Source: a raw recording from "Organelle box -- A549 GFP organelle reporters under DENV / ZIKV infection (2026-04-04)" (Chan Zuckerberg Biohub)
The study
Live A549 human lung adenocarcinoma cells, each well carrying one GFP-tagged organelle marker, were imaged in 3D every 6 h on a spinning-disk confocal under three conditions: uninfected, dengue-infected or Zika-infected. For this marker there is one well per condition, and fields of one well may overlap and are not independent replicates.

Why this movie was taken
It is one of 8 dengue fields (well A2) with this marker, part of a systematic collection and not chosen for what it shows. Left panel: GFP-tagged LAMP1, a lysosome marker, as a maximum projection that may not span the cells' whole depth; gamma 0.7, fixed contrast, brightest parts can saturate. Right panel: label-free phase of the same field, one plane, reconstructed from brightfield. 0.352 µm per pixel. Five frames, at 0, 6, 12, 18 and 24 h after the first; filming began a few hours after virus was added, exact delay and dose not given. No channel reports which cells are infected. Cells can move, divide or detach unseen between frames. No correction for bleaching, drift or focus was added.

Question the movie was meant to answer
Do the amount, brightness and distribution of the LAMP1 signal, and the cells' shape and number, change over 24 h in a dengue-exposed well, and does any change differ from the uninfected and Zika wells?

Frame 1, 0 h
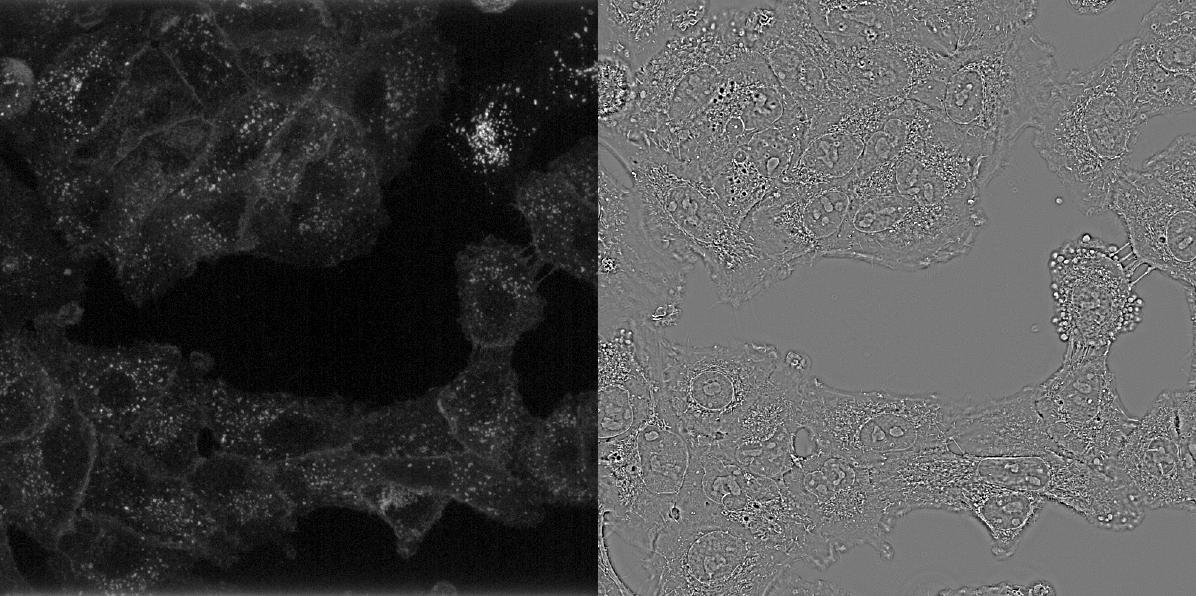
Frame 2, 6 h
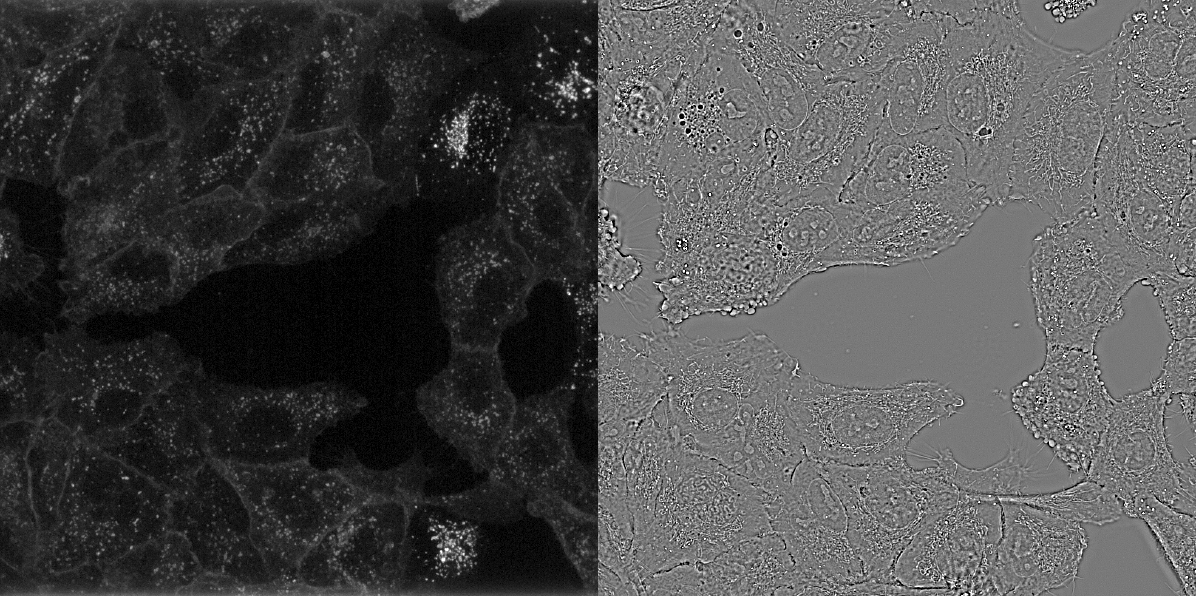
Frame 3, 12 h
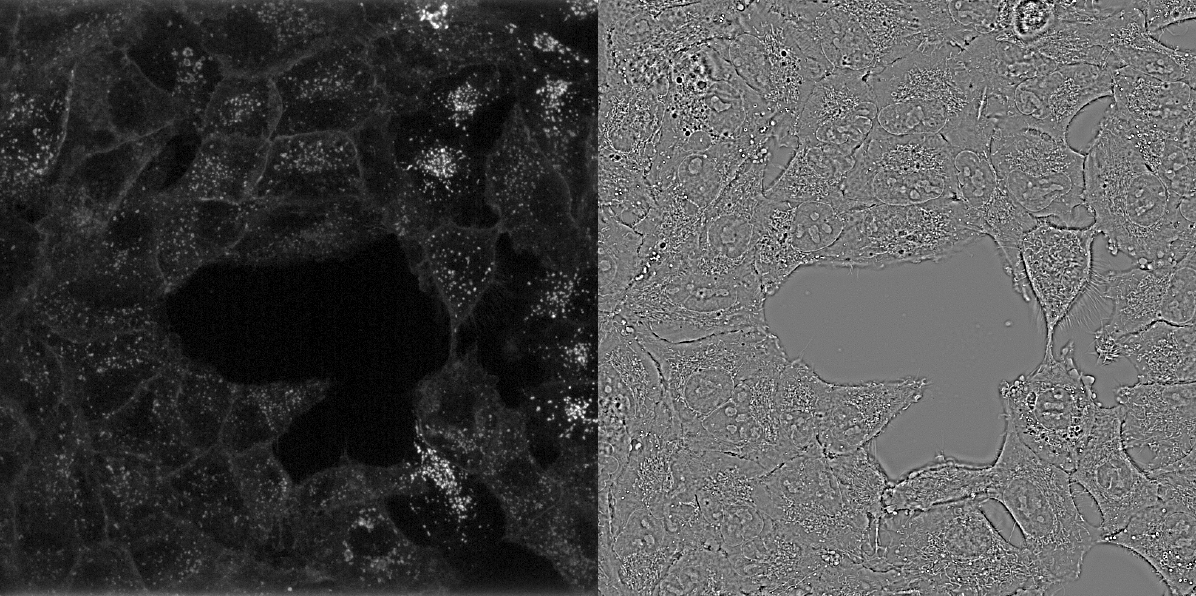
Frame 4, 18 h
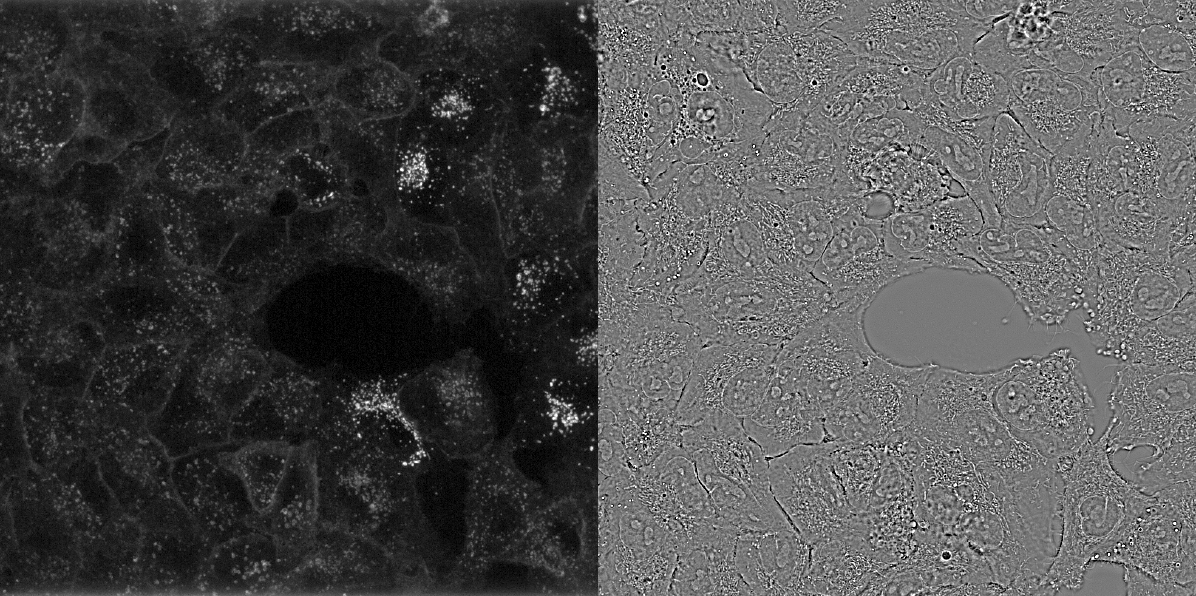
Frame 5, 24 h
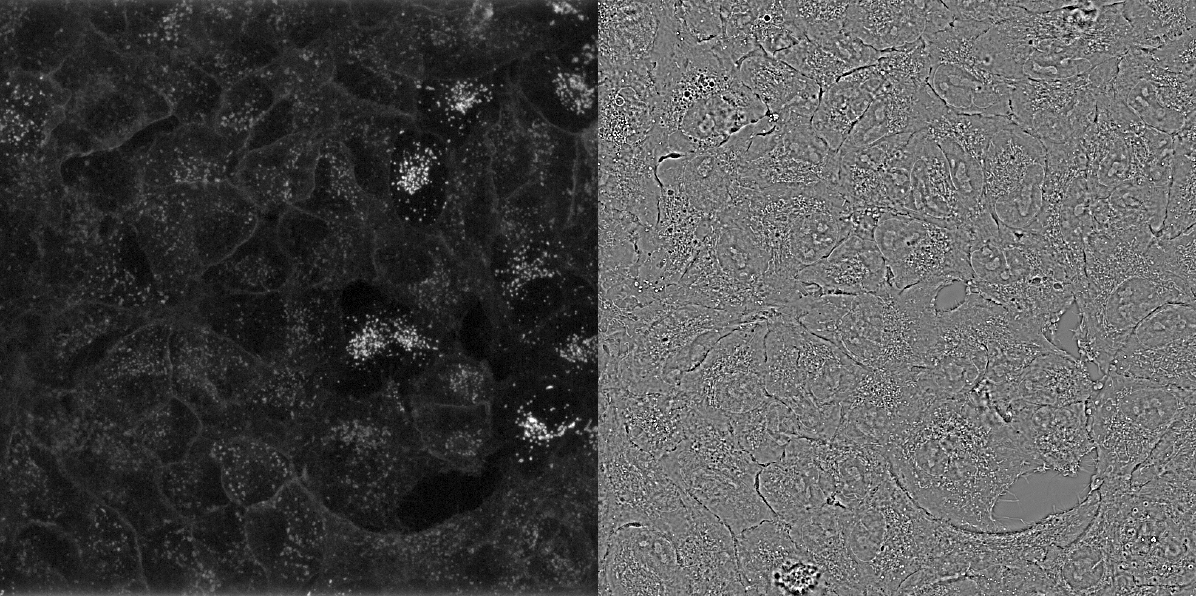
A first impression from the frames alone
Bright-lysosome cells show less surface and diffuse LAMP1 than their dim neighbours. Seen: these cells hold intensely bright puncta, but the cell area around them is nearly as dark as empty substrate and lacks the outlined border of dim cells. At 12 and 24 h dark zones around bright clusters are cell-covered in phase. Inference: simple overexpression of one LAMP1 fusion should raise surface signal too, so the inverse pattern suggests different sorting or retention, free GFP or a cleaved tag held in lysosomes, autofluorescent granules, or an admixed line carrying another GFP-tagged vesicle marker. Two cell classes would make field-average LAMP1 values misleading. The contrast also occurs in Zika fields, so it is not dengue-specific.

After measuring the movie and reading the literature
Brightest-lysosome cells carry the least diffuse marker
In a dengue-exposed field, all 22 sightings of a handful of cells with unusually bright lysosome-like granules showed less of the same marker between the granules than typical neighbours did, but why is untested.

LAMP1 cycles between the cell surface and lysosomes, so a cell making more tagged LAMP1 should have both brighter lysosomes and a brighter outline. A few cells in these movies break that rule. Why they do so is untested: there is no untagged control, second colour, surface stain or genotype.

In the main dengue field, a handful of cells hold lysosome-like granules with peaks two to three times those of ordinary cells, yet the space between granules is dim. Measured away from granules and their haze, the diffuse level was below the dim-cell median in 22 of 22 sightings and below the 5th percentile in 20 of 22. These are repeated views of few cells. The loss is partial, roughly 40-50%, so 'nearly as dark as empty substrate' goes too far. Phase images show nuclei and organelles in the dark zones. Missing outlines were measured at only one free edge; the rest is visual.

The pattern repeats in DENV_1 (4 of 4 sightings) and ZIKV_2 (3 of 3), apparently one cell each. ZIKV_8 is mixed: 4 of 10 sightings are clearly low, but three have normal or high diffuse signal. The two uninfected movies show no such cell. They are one overlapping area, so this says little about infection. There, granule and diffuse signals rise together, and one cell is bright in both.

Other measurements went against a simple story. DENV_5 as a whole shows no significant trend, and 7 of 18 bright sightings were not dimmer than a wider surrounding ring, which often takes in gaps or the cell's own dark area.

The state lasts. One bright cell is followed at 12 h by two adjacent bright cells. Their summed granule signal, 327, resembles the earlier 307 and reaches 415 by 24 h, while ordinary patches read 4-82. A division is likely but was not seen, and it is a single case.

A maximum projection of limited depth, display gamma or saturation could distort levels. Normal neighbours beside each dark cell, and a pattern that moves with the cells, make these poor explanations.

The best-supported account is a mixed reporter culture with a minority carrying a differently inserted, truncated or cleaved tag held in lysosomes. Autofluorescence, altered LAMP1 recycling and an admixed line remain open. The nearest opened paper shows that disturbed sorting raises surface LAMP1 (PMC13193097); the opposite imbalance in a spontaneous minority is what is left as new. There is no source paper.

The practical point is firmer than the cause: a few cells can dominate granule brightness, so field-average LAMP1 values may depend on how many of them a field contains.

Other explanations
- Autofluorescent granules (lipofuscin-like or lamellar bodies) in cells with little or no tag, about 0.2. For: a weak tag is implied by the experiment's name; low diffuse signal. Against: granule peaks 2-3 times those of ordinary cells in DENV_5; granule mass in the one tracked case is kept and rises (305 to 415 over 24 h). Not tested: no untagged cells or second band.
- Physiological state of the same reporter (more lysosomes, faster uptake from the surface, less recycling), about 0.18. For: LAMP1 surface share is regulated (PMC13193097); intermediates in ZIKV_8. Against: near two-class puncta mass in DENV_5; both members of the pair keep it.
- Admixed line with another GFP marker, about 0.08. For: other lines were in the experiment. Against: puncta cluster beside the nucleus like lysosomes; no clear rings or even scatter.
- Optical or processing artefact, about 0.04. Bright cells sit beside normal neighbours and the pattern moves with them; saturation under 1% of boxed pixels. A projection missing some depth could lower the diffuse level in a cell, but would have to do so selectively in these cells at every time point.
- Simple overexpression of one fusion: disfavoured, as diffuse signal should rise.

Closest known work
Nearest opened: PMC13193097 (passages). Newly made LAMP1 passes through the plasma membrane; Arl8b loss raises surface LAMP1 by Rab11a recycling; the Y404A mutation gives minimal overlap with active lysosomes. Same: surface and lysosomal LAMP1 can trade off. Left as new: a spontaneous minority in a reporter culture with the opposite imbalance.
- PMC3931630 (passages): tags on lysosomal proteins can be cleaved or alter targeting. Same: a possible cause. Differs: soluble proteins with mCherry; no LAMP match.
- PMC11785080 / PMC12393879 (abstracts only): C-terminal GFP and expression level alter emerin traffic.
- PMC9349041 (passages): endogenous-tag localisation atlas; no LAMP1 match.
No paper found reports this class in a LAMP1 reporter line; the last search was refused, so coverage is limited.

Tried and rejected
- Low-percentile floor over all puncta peaks: contaminated by free edges; replaced by puncta-masked, cell-covered measures.
- Hand-drawn boxes: some substrate and cytoplasm boxes fell on mixed ground, so they are not relied on.
- Looser puncta mass: one ordinary patch read 242, so it lacked specificity; replaced by a stricter threshold.
- Phase signal at puncta: small, inconsistent; granule identity not resolved.
- Saturation and bleaching do not explain it.
- Infection specificity: not testable, because the two uninfected movies are one area.

